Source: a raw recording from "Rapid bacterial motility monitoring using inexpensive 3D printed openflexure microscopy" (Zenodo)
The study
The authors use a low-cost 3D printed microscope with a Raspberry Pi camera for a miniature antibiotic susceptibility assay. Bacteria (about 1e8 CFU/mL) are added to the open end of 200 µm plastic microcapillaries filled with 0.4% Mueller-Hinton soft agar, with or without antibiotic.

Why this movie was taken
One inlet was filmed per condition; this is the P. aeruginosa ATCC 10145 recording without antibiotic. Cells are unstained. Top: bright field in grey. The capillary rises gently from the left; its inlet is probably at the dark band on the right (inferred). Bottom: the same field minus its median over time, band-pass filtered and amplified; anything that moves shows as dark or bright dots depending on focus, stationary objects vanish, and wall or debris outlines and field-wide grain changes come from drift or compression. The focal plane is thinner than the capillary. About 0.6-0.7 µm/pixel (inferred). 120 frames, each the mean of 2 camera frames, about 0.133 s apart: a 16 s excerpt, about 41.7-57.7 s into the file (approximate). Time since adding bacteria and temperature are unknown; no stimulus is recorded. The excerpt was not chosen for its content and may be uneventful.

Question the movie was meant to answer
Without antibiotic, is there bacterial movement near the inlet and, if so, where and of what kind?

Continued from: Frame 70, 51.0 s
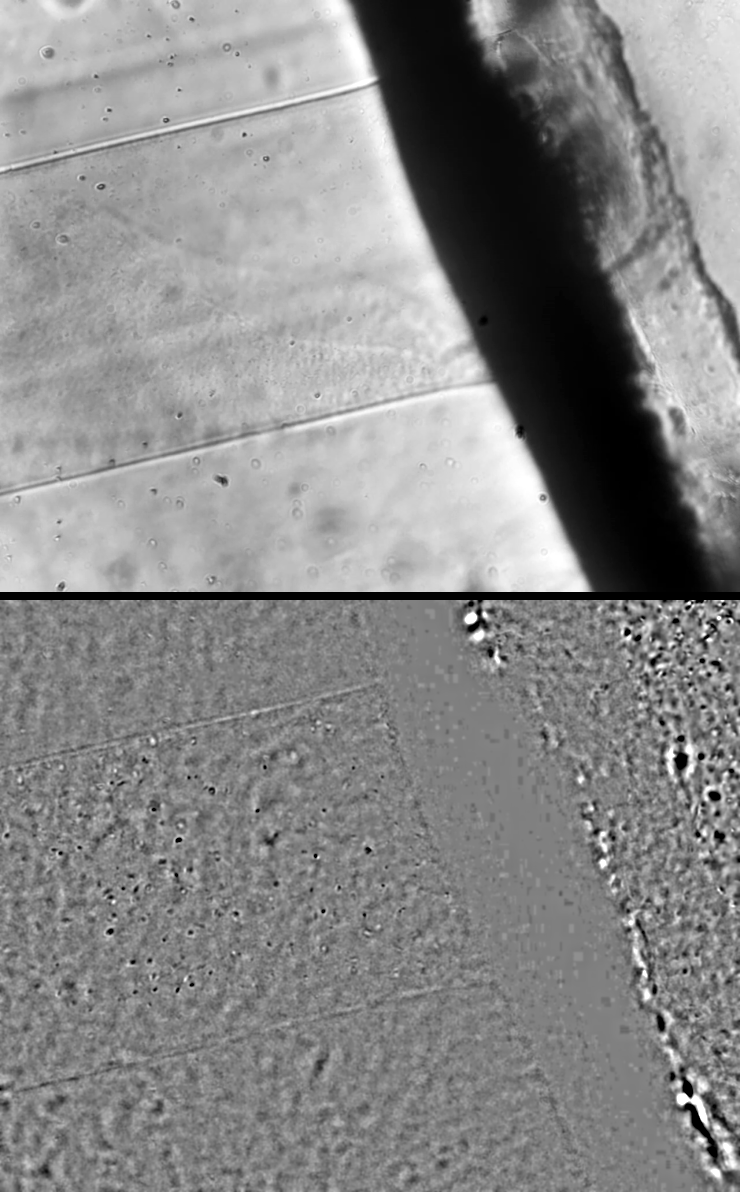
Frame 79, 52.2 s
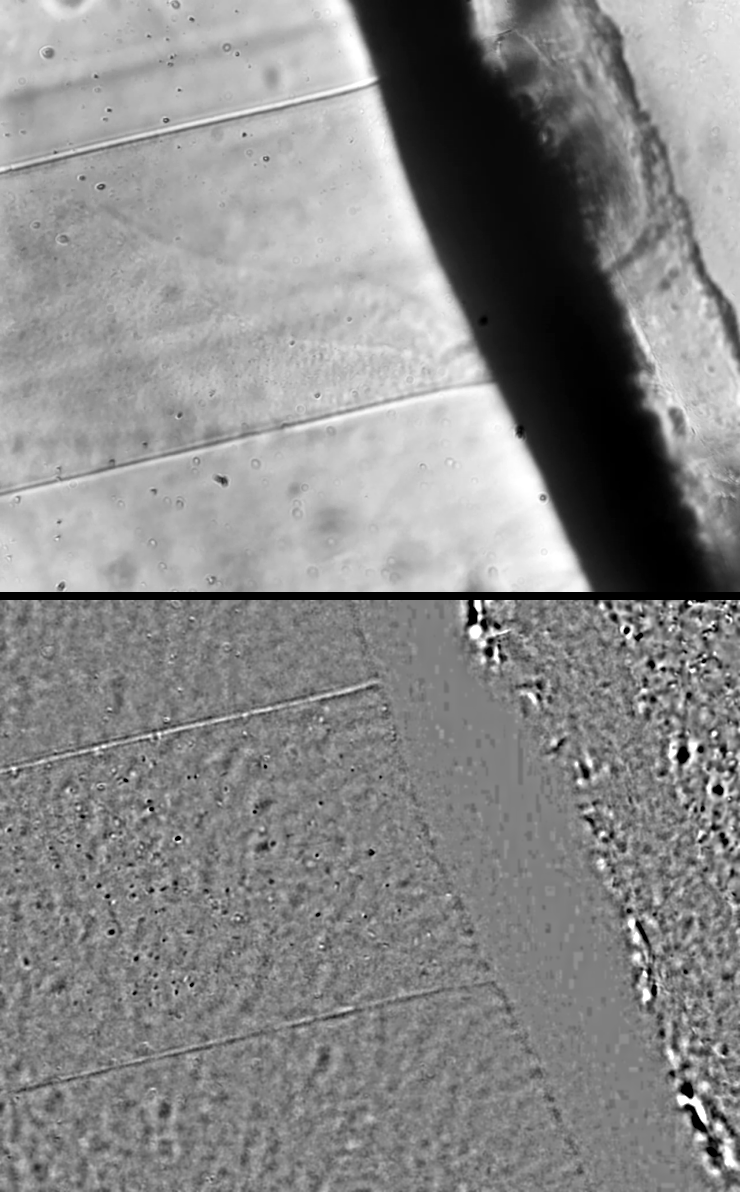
The swimming *P. aeruginosa* diverge. One of the two that ran side by side continues toward the lower wall for another 25 µm, while a further cell sets off from mid-lumen toward the upper wall and away from the inlet, covering about 29 µm in 1.2 s. Both hold near 24 µm/s. Their separate headings confirm that each is self-propelled, and the first has now gone about 60 µm in three seconds, further than a tight mesh would be expected to allow.

Several neighbours are still held in place. One near the inner edge of the dark band shifts only about 1-2 µm over the whole 1.2 s, and one in mid-lumen and the close pair in the lower lumen hold as tightly. That suits cells lodged in agar pores or pausing, but a small non-swimming cell would also diffuse only about 1-2 µm in that time.

Some dots between mid-lumen and the band fade without visible departures, probably leaving the focal plane.

Beyond the band, two large dark spots keep their spacing while shifting together by a few µm. That fits gentle flow in the liquid outside the capillary and not independent swimming; the stage does not shift by that much.

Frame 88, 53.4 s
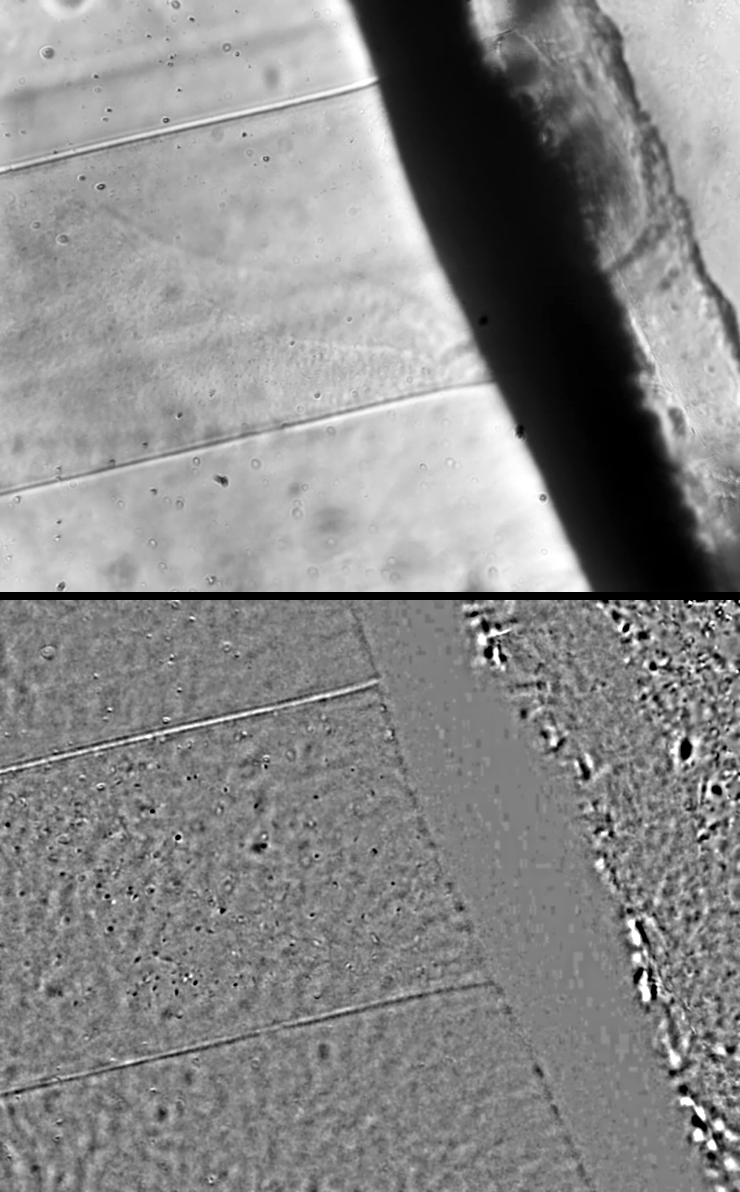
A *P. aeruginosa* that was already running away from the inlet goes on deeper into the lumen, covering about 33 µm in 1.2 s at 27 µm/s. Another in the lower middle swims about 19 µm inward in 1.1 s. Directed travel of this kind is flagellar; a drifting cell would have moved little more than 1 µm.

Near the inner edge of the dark band, a small dot becomes distinct at about 52.6 s, holds within 1-2 µm, then fades by 53.4 s. A cell bobbing or tilting in an agar pore would do this, as would Brownian motion. Its neighbour, the dot followed earlier, dims while creeping about 2 µm toward the band, too slow to need flagellar thrust. The group in the lower lumen stays together but rearranges over a few µm. These cells and the runners are probably the same species in different states, paused or trapped against swimming, although permanently non-motile cells cannot be excluded.

The large mid-lumen spot darkens in place, still suggesting a particle or clump. Beyond the band, the two large spots creep on in the same direction by about 2-4 µm, supporting slow flow outside the capillary, while one of them lengthens.

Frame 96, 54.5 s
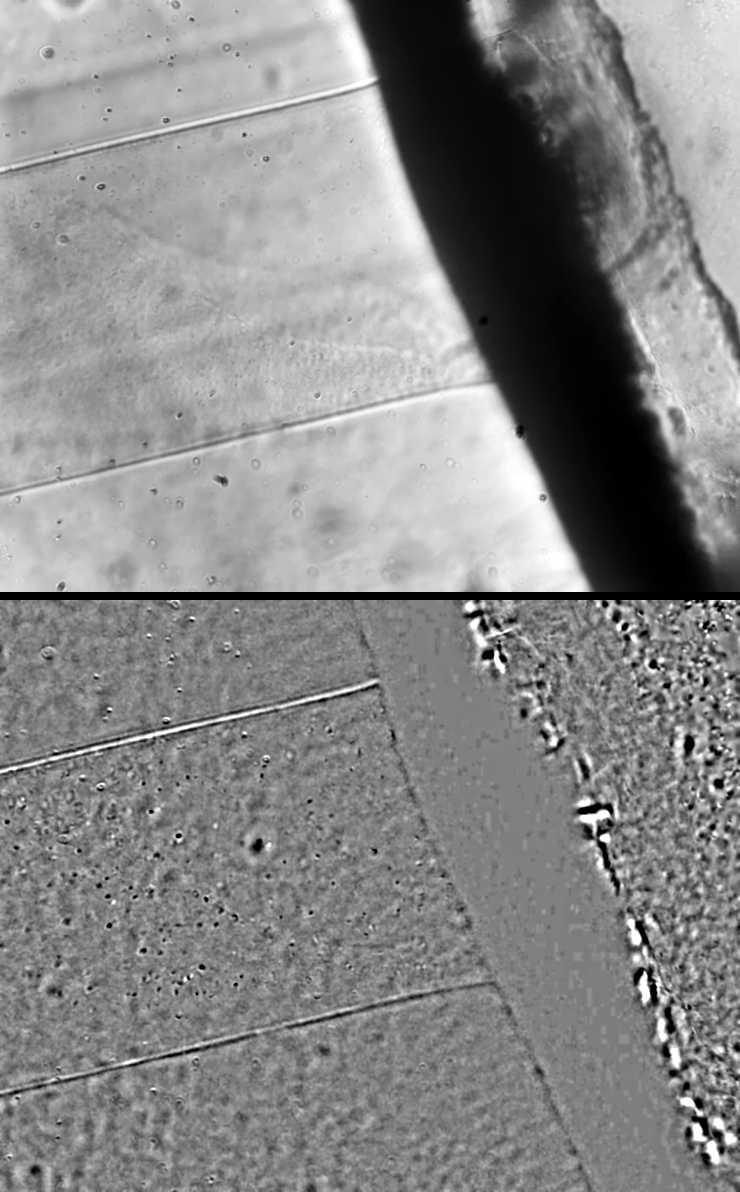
Runs cross the lumen in different directions again. One *P. aeruginosa* in the lower half swims about 23 µm toward the inlet in 1.1 s, while another above mid-lumen swims about 20 µm toward the upper wall in the same second. At close to 20 µm/s they outpace diffusion more than tenfold. Movement toward the inlet as well as away from it shows that individual cells explore both ways.

Most dots stay local. The one near the inner edge of the dark band holds within about 1 µm, so its earlier creep toward the band has not continued. That fits a cell lodged in an agar pore or diffusing slowly. The group in the lower lumen persists with small rearrangements and contrast changes; trapped cells with active motors could look like this, but so could non-swimming cells.

The large mid-lumen spot becomes a compact dark core with a bright rim without leaving its place, again suggesting a refocusing particle or clump. Beyond the band, the two large spots shrink and move only slightly, with no swimming run. A blocky structure appears abruptly at the debris edge by 54.3 s and then stays put, more like a local compression step or debris shift than bacterial movement.

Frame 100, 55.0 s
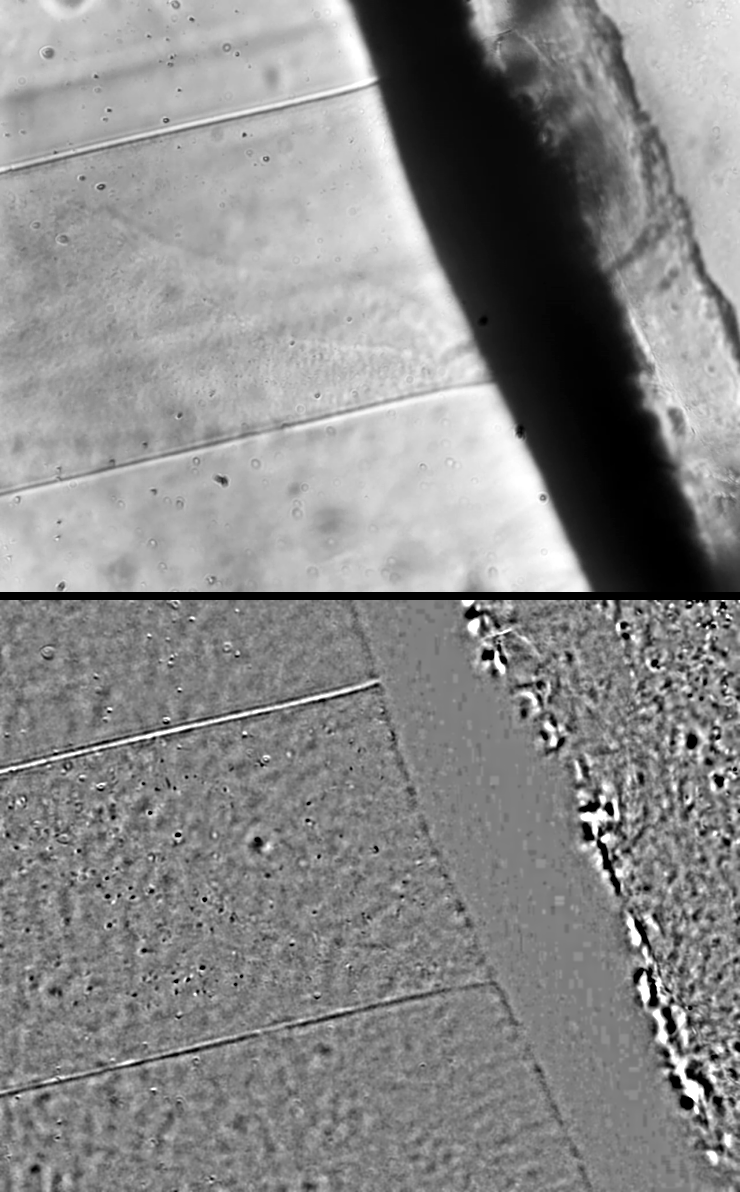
Even in this half second a *P. aeruginosa* can be seen travelling: one in the lower middle of the lumen moves about 9 µm toward the lower wall at roughly 17 µm/s. A freely diffusing cell would move only about 1 µm in this time, so this short displacement still points to a turning flagellum.

Most other dots stay local. The one near the inner edge of the dark band keeps its place to within about 1-2 µm, which fits either pore trapping or an idle motor. A fainter dot becomes distinct farther into the lumen by 55.0 s without a visible approach, probably a cell entering the focal plane.

Deeper in, the group in the lower lumen remains recognisable, while dots in mid-lumen fade and rearrange without a shared direction, giving no sign of flow. The wall outlines barely change, so sideways drift is an unlikely cause of that rearrangement.

The large mid-lumen spot loses some of its bright rim in place. Beyond the band, a large spot becomes rounder with almost no travel, more like wobble or refocusing than swimming.

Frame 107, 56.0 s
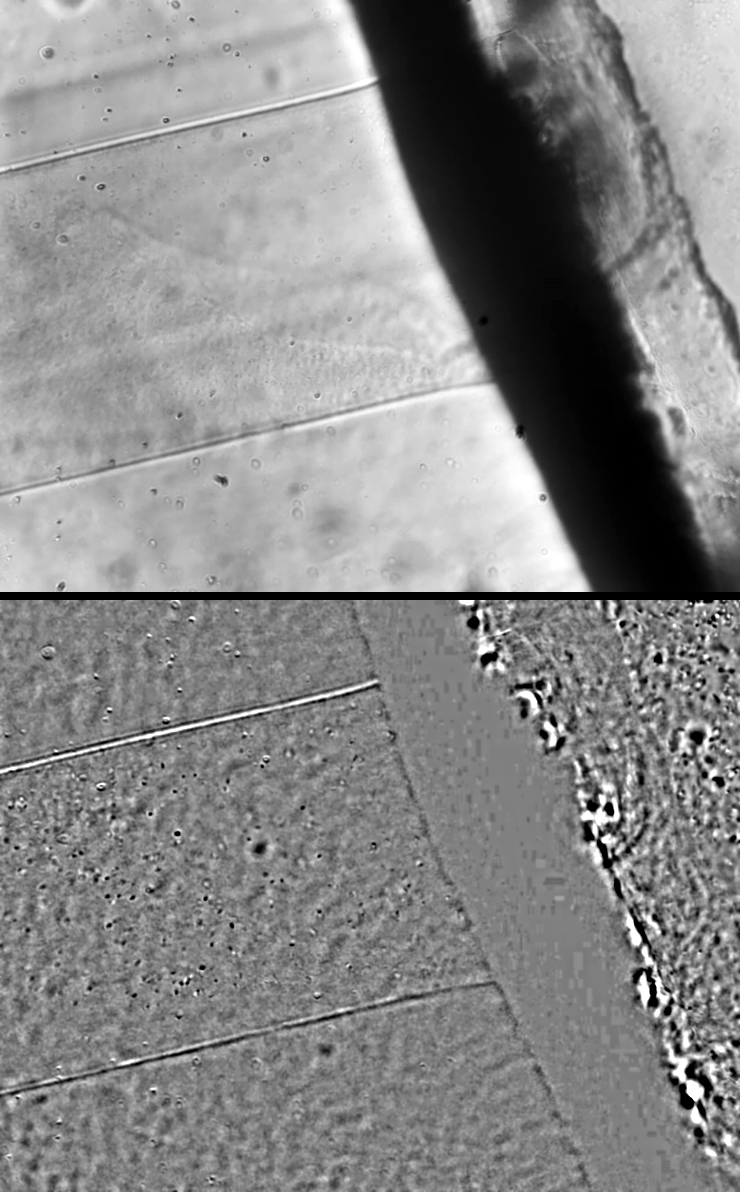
Swimming *P. aeruginosa* remain a minority among mostly local cells. One in the lower middle of the lumen runs inward, away from the inlet, for about 13 µm in 0.7 s at just under 20 µm/s. The cell heading for the lower wall also keeps going, about 12 µm in 0.9 s. Such steps are too long and too straight for Brownian motion.

The dot near the inner edge of the dark band shifts only about 2 µm while its contrast changes from mainly dark to partly bright. It has stayed within about 4 µm since before 50 s. A cell tilting or bobbing in an agar pore would do this, but so would slow diffusion of an idle cell.

Deeper in, the group in the lower lumen persists with small rearrangements, and dots elsewhere gain or lose contrast without a shared direction that would suggest flow.

The large mid-lumen spot becomes a darker core after shifting a few µm, while a spot outside the capillary also darkens. Refocusing probably contributes to both, so some contrast changes among the cells may share that cause. Beyond the band, one large spot gains a bright rim with little travel, again giving no evidence of swimming.

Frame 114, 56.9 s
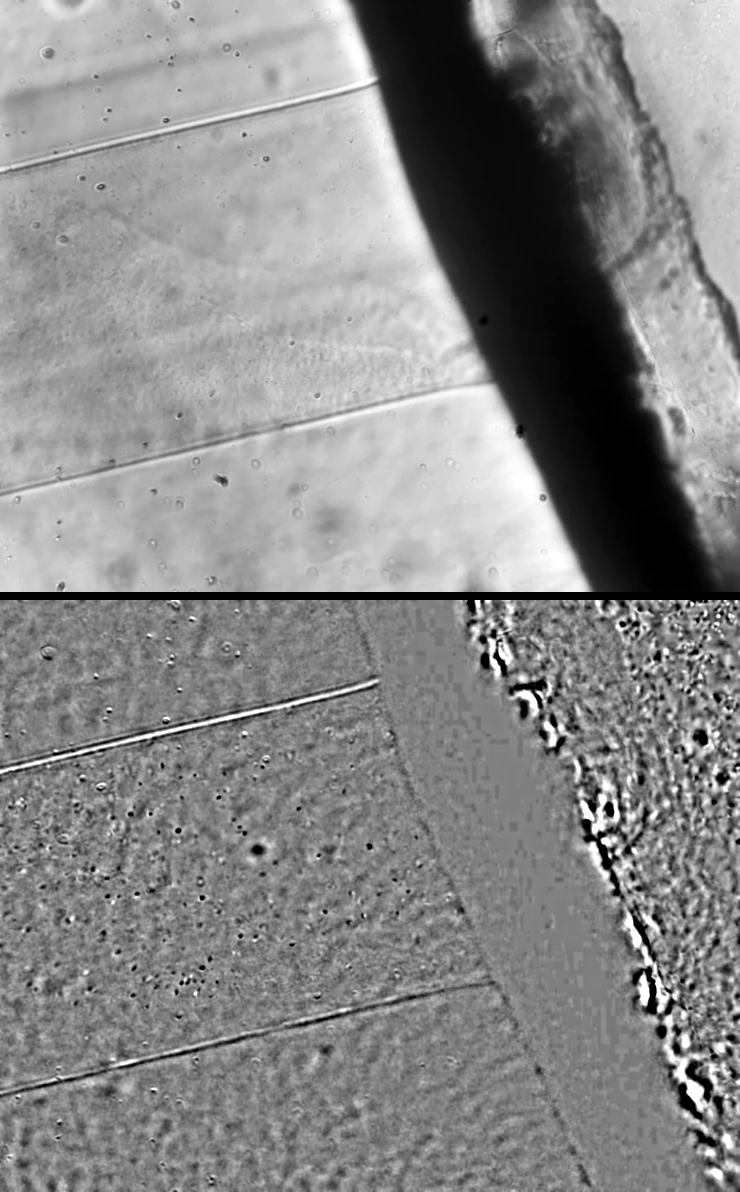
A *P. aeruginosa* swims close to the inlet. Starting in the upper lumen near the dark band, it travels about 23 µm in 0.9 s, at 25 µm/s, in a straight line toward the lower wall and slightly inward. A second cell in the lower lumen on the inlet side runs about 14 µm inward in 0.7 s. So the region beside the band holds vigorous swimmers as well as stationary cells, and the sparser dots there do not mean that cells have lost motility.

The persistent dot near the inner edge of the dark band is the contrast. Its partly bright appearance returns to a compact dark spot by 56.5 s while it shifts only about 2 µm. A cell moving slightly in depth within a pore would do this, with or without a turning flagellum, and so would Brownian tumbling; but the video compression refreshes the whole field at about 56.1 s, so the timing of that change is uncertain.

Nearby, a few faint dots become distinct around 56.5 s, either cells entering the focal plane or detail restored by the refresh. The group in the lower lumen persists with small rearrangements, and no shared motion suggests flow.

Beyond the band, the large spot loses its bright rim while shifting only a few µm.

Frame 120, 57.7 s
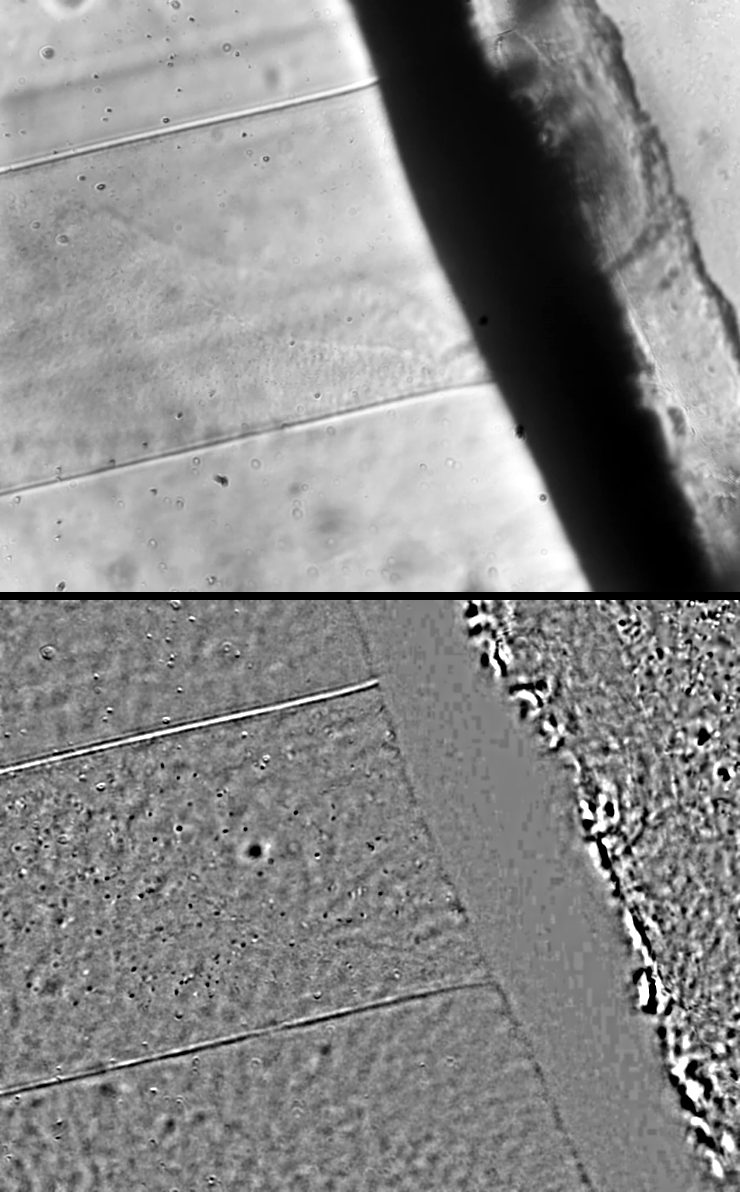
The excerpt ends with *P. aeruginosa* still swimming near the inlet. The cell that set off beside the upper wall covers another 19 µm in 0.8 s on the same straight course, about 42 µm in 1.7 s altogether at 24 µm/s. The persistent dot near the inner edge of the dark band, by contrast, stays within about 1-2 µm while its compact dark contrast becomes mixed again by 57.7 s, as a cell tilting or bobbing in a pore would, or one in Brownian motion. The group in the lower lumen loosens without a shared direction.

Slight refocusing probably contributes to contrast changes elsewhere: a curved outline fixed in the agar near the lower wall becomes clearer and the large mid-lumen spot regains its bright rim.

Over these 16 s, bacteria do move inside the capillary near the inlet, and in two ways. A minority make runs of tens of µm at roughly 15-30 µm/s, too fast and straight for diffusion and too varied in direction for flow. Most stay within a few µm, whether trapped, paused or non-motile. Longer tracks of those local cells, compared with killed cells, would show how many still have working flagella.

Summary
*Pseudomonas aeruginosa* swims with a polar flagellum. In soft agar the mesh usually breaks swimming into short runs separated by trapping or pauses [PMC13188907]. Here cell-sized moving objects already occupy the capillary at 41.7 s, densest deeper in the lumen. Throughout the excerpt a minority swim: about 37 straight tracks exceed 16 µm, typically at 15-25 µm/s. The fastest moves near 30 µm/s in mid-lumen at 42-43 s, two run side by side at 50-51 s, and one crosses 42 µm close to the inlet at 56-57.7 s. Most other cells stay within about 3 µm over a second, including a dot near the dark band that remains within about 4 µm from 49.4 to 57.7 s. Some appear or vanish as they cross the thin focal plane. Nearby cells run in different directions while neighbours stay put, so flow is not the cause. No clear division or spreading front is seen. Swimming continues from start to end.

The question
Answered: yes, bacteria move inside the capillary near the inlet, and part of that movement is flagellar swimming. Diffusion would carry a cell about 1-1.5 µm in a second, against 15-30 µm for the runners. No such track occurs outside the capillary walls, and none survives when frame order is scrambled. Runs are commonest in mid-lumen and deeper, with a few beside the presumed inlet (43-44 s and 56-57.7 s); they occur among a larger number of local cells that may be trapped, paused or non-motile. In the gentamicin and two ceftazidime recordings of the same dataset, the same test finds no runs beyond chance, although dots still jiggle there. That fits lost swimming under drug, but with one recording each and unknown incubation times it is not a measured drug effect. Cells that never move are invisible in the motion panel, so the motile fraction is unknown.

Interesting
1. Some cells run 40-65 µm at nearly liquid speed (42-45, 50-54, 56-57.7 s). In 0.3% agar the related *P. putida* averages runs of about 5 µm [PMC12205082]. The gel near this inlet may contain wide channels, be diluted, or have parted from the wall. The runs are sure, the cause is a guess. Test: track beads in the same gel to map open space.

2. About 30 of the 37 long tracks head away from the dark band, although local dots show no shared drift. Cells may be entering along a nutrient or oxygen gradient; some tracks may be the same cell, and the sample is small. Moderate confidence in the bias, low in the cause. Test: longer recordings of wild type and chemotaxis mutants.

3. Beyond the band, large spots creep together along it at about 2-3 µm/s (41.7-57.7 s) and do not swim. The liquid outside is probably drifting slowly and carrying clumps or debris, while the lumen stays still. Fairly sure of the drift, not of what the spots are. Test: live/dead staining, with a cell-free control.

